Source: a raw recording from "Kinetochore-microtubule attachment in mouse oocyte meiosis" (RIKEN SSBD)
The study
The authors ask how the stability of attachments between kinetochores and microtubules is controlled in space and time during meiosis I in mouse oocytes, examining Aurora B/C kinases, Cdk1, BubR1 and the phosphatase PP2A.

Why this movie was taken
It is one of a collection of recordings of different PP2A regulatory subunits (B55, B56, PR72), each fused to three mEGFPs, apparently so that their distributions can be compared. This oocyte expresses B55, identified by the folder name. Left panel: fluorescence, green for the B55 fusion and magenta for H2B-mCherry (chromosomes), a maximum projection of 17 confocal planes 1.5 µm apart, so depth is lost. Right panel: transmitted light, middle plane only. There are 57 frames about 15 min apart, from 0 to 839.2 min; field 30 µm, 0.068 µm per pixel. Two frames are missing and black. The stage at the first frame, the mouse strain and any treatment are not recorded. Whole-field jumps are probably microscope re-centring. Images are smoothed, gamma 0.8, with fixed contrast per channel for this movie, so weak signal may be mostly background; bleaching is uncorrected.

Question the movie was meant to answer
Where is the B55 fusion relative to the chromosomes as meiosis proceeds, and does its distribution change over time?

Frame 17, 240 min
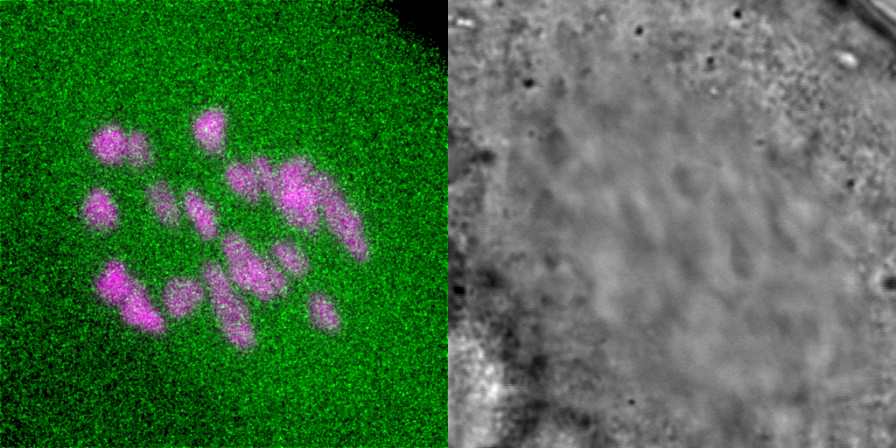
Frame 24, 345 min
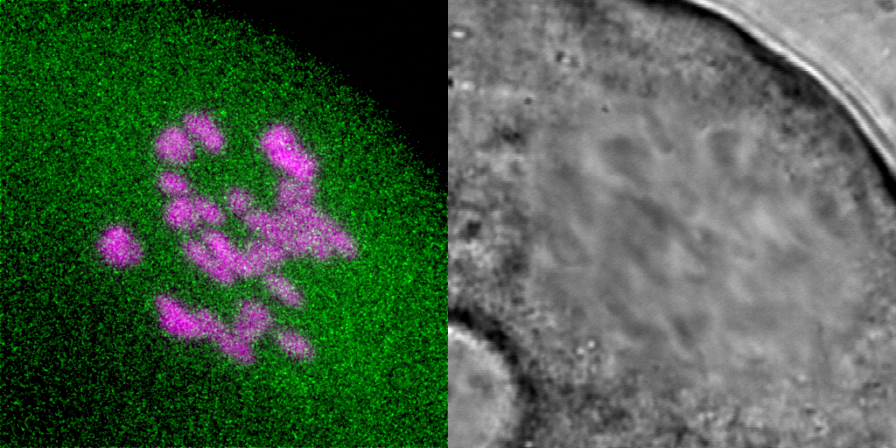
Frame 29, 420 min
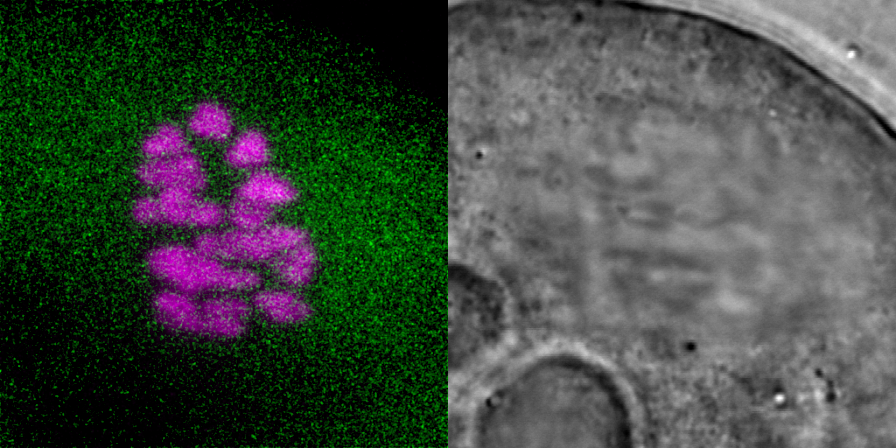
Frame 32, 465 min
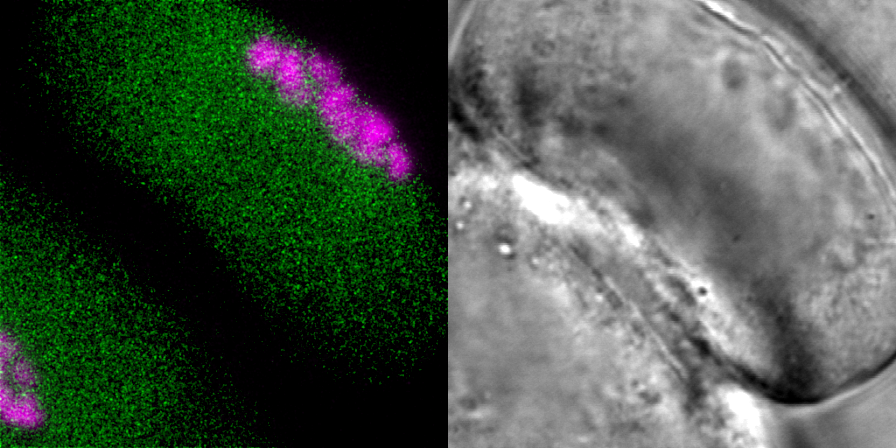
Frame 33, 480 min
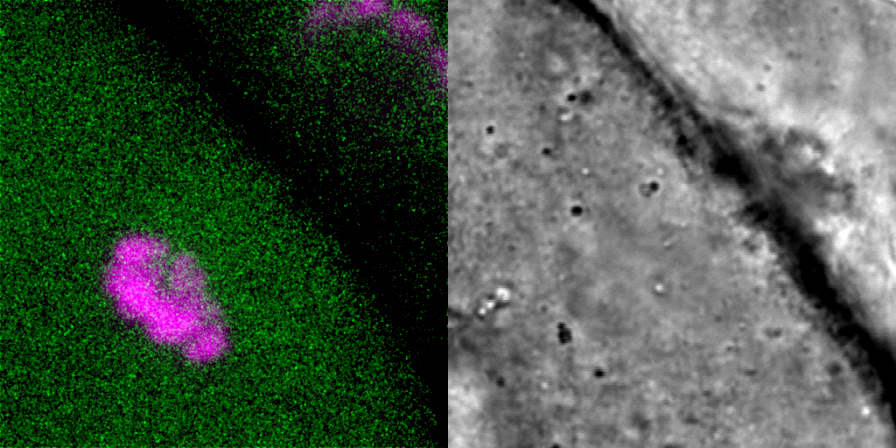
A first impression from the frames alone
The presumed meiosis I axis turns steadily, from parallel to the cortex towards perpendicular by division. At 165-300 min the elongated bivalents point roughly along the nearest cortex. By 345 min they lie obliquely, at 405-420 min more obliquely still, and at 465 min the two chromosome sets are separated nearly perpendicular to that cortex. By eye this is roughly 90-100 degrees in one consistent direction, with about 40 degrees of it between 420 and 465 min. The cortex and the droplet keep nearly the same bearing from about 330 to 420 min, so turning of the whole oocyte in the image plane does not easily explain that part. The mouse meiosis I spindle is usually described as migrating along its own axis, pole first. Here a spindle lying close to the cortex seems to pivot instead, with the last part close to or during anaphase. That the turn makes polar body formation possible is my inference.

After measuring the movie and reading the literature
One egg's spindle swings outward near division
In one mouse egg, seen in flattened images, the chromosomes lay lined up along the nearby cell edge until about 100 minutes before division was seen, and had swung partly outward by 30 minutes before it; a second egg that could be measured well did not do this.

What could not be tested comes first: there are no 3D stacks, no spindle label, the 450 min frame is black, and the cortex is out of view before about 255 min. A maximum projection can turn a tilt in depth into an apparent turn, so everything below is a projected angle.

In a mouse oocyte's first division the spindle must end with one pole facing out. The first reader saw the spindle in this movie (L16) lie along the cortex and turn steadily to perpendicular. I measured its axis from the bivalents and, independently, from the texture in transmitted light. Both turn one way: -67 and -66 deg at 165 min, -45 and -38 at 345, -7 and -9 at 420, +9 and +20 at 435. The separated sets at 465 min lie along about +42, roughly perpendicular to the polar-body plate. The reader's total is about right.

The steadiness is not. The axis stayed within about 11 deg of the cortex tangent from 255 to 360 min, then lay 15-20 deg off at 405-420 and 39-50 off at 435. Two droplets and the cortex normal turned only 5-6 deg net from 375 to 435 min, so in-plane turning of the whole cell does not explain the late change. But the evidence is thin: the clear departure rests on 435 min, where the cortex fit is poorest; the droplets swing 17 deg between 405 and 420; and with the droplets as reference the angle does not rise steadily. Plate shape would put the outward tilt earlier than the bivalents do.

Nor does it repeat clearly: 0 of 4 other movies. In L3, the one other movie measured well, the spindle stayed within 5 deg of parallel by texture until the last frame before division, and the sets separated along the same image axis. In L8 two poor cortex fits disagree. L17 and L19 are unusable. A side-on spindle may simply leave pole-first where the edge curves.

The nearest paper opened, PMC6168559, already describes the parallel-then-rotate view, questions it, and reports non-perpendicular meiosis I spindles at anaphase onset. What might be new is only the timing, before separation, in one oocyte. The source abstract does not mention orientation and the paper was unavailable.

I put a real late-metaphase reorientation in L16 at about 50%. Its cause, and any role in polar body formation, are untested.

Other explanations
1) Whole-oocyte turning or re-centring. For: before about 360 min the axis stays nearly along the cortex as both change in the image; droplets swing 17 deg between 405 and 420. Against: net droplet and cortex change of 5-6 deg from 375 to 435 min. About 10% for the late part; about 50% for the early part.
2) 3D tilt or roll of the oocyte or spindle, seen in projection. The maximum projection alone could produce an apparent change of angle, and planes 1.5 um apart cannot be recovered from this copy. For: L17 and L19 show end-on or blob-like shapes. Against: in L16 the fibres stay coherent in the single transmitted-light plane. About 25%.
3) Axis or cortex mis-measured as bivalents cluster and at the poorly fitted 435 min frame. For: H2B SD 29 deg at 405 min, H2B not monotonic. Against: the two panels agree within 5 deg at 405-420 and 11 deg at 435. About 15%.
4) No pivot needed: a side-on spindle leaves pole-first along its own axis where the edge curves, and protrusion and furrowing remodel the cortex. L3 fits; L8 may. In L16 it could explain part of the last 22-33 deg, not the change before 435 min.
The percentages overlap, since more than one may contribute.

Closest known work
Nearest opened: PMC6168559 (passages), mouse meiosis I live imaging. Same: it describes a published view in which a metaphase I spindle parallel to the cortex rotates 90 deg following anaphase, says this seems at odds with pole-first migration, defines the spindle-cortex angle, and reports most spindles perpendicular at anaphase onset but also a non-perpendicular class (theta >=10 deg; midzone-to-cortex 7.1 um, n=14, against 23.8 um, n=16). Differs: the passages give no time course of a turn before separation, and its migration analysis kept only spindles that held orientation. Left as possibly new: only the timing, a partial turn before separation, in one oocyte.
PMC8448345 (passages): parallel-to-perpendicular rotation, but in meiosis II after activation.
PMC3179692 (passages): meiosis II rotation with cap protrusion and midzone furrow, blocked by myosin II inhibition.
PMC7341875 (passages): meiosis I migration; includes only spindles that keep orientation.
PMC7125192 (passages): no cortex-angle series in what was returned.
PMC3587830: unavailable, not read. Elbaz 2010, cited for the parallel view, was seen only as a reference.

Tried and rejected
Object-by-object bivalent fits fail once chromosomes touch. The plate long axis was used only as a check at 435 min; at 375-420 it gives +12, +31, +8, +16 deg, which differ from the tensor by 23-56 deg and, taken as the axis, would put the outward tilt earlier. First transmitted-light cortex fits were pulled by granules: nearest-point tangents discarded, whole-arc chords kept as rough values. On those chords L16 is 20, 15, 18, 6, 8, 1, 9, 6, 21, 27, 37 deg off the tangent at 285-435 min. Circle fits at 270-330 min (residual 13-30 px) and in L8 (6-20 px) not trusted. Green-outline values after 390 min down-weighted as signal fades (6, 10, 15, 44 deg at 390-435). Automatic droplet detection failed; hand-seeded fits worked. Granule tracking not attempted at 15 min intervals. First script failed on a missing module.

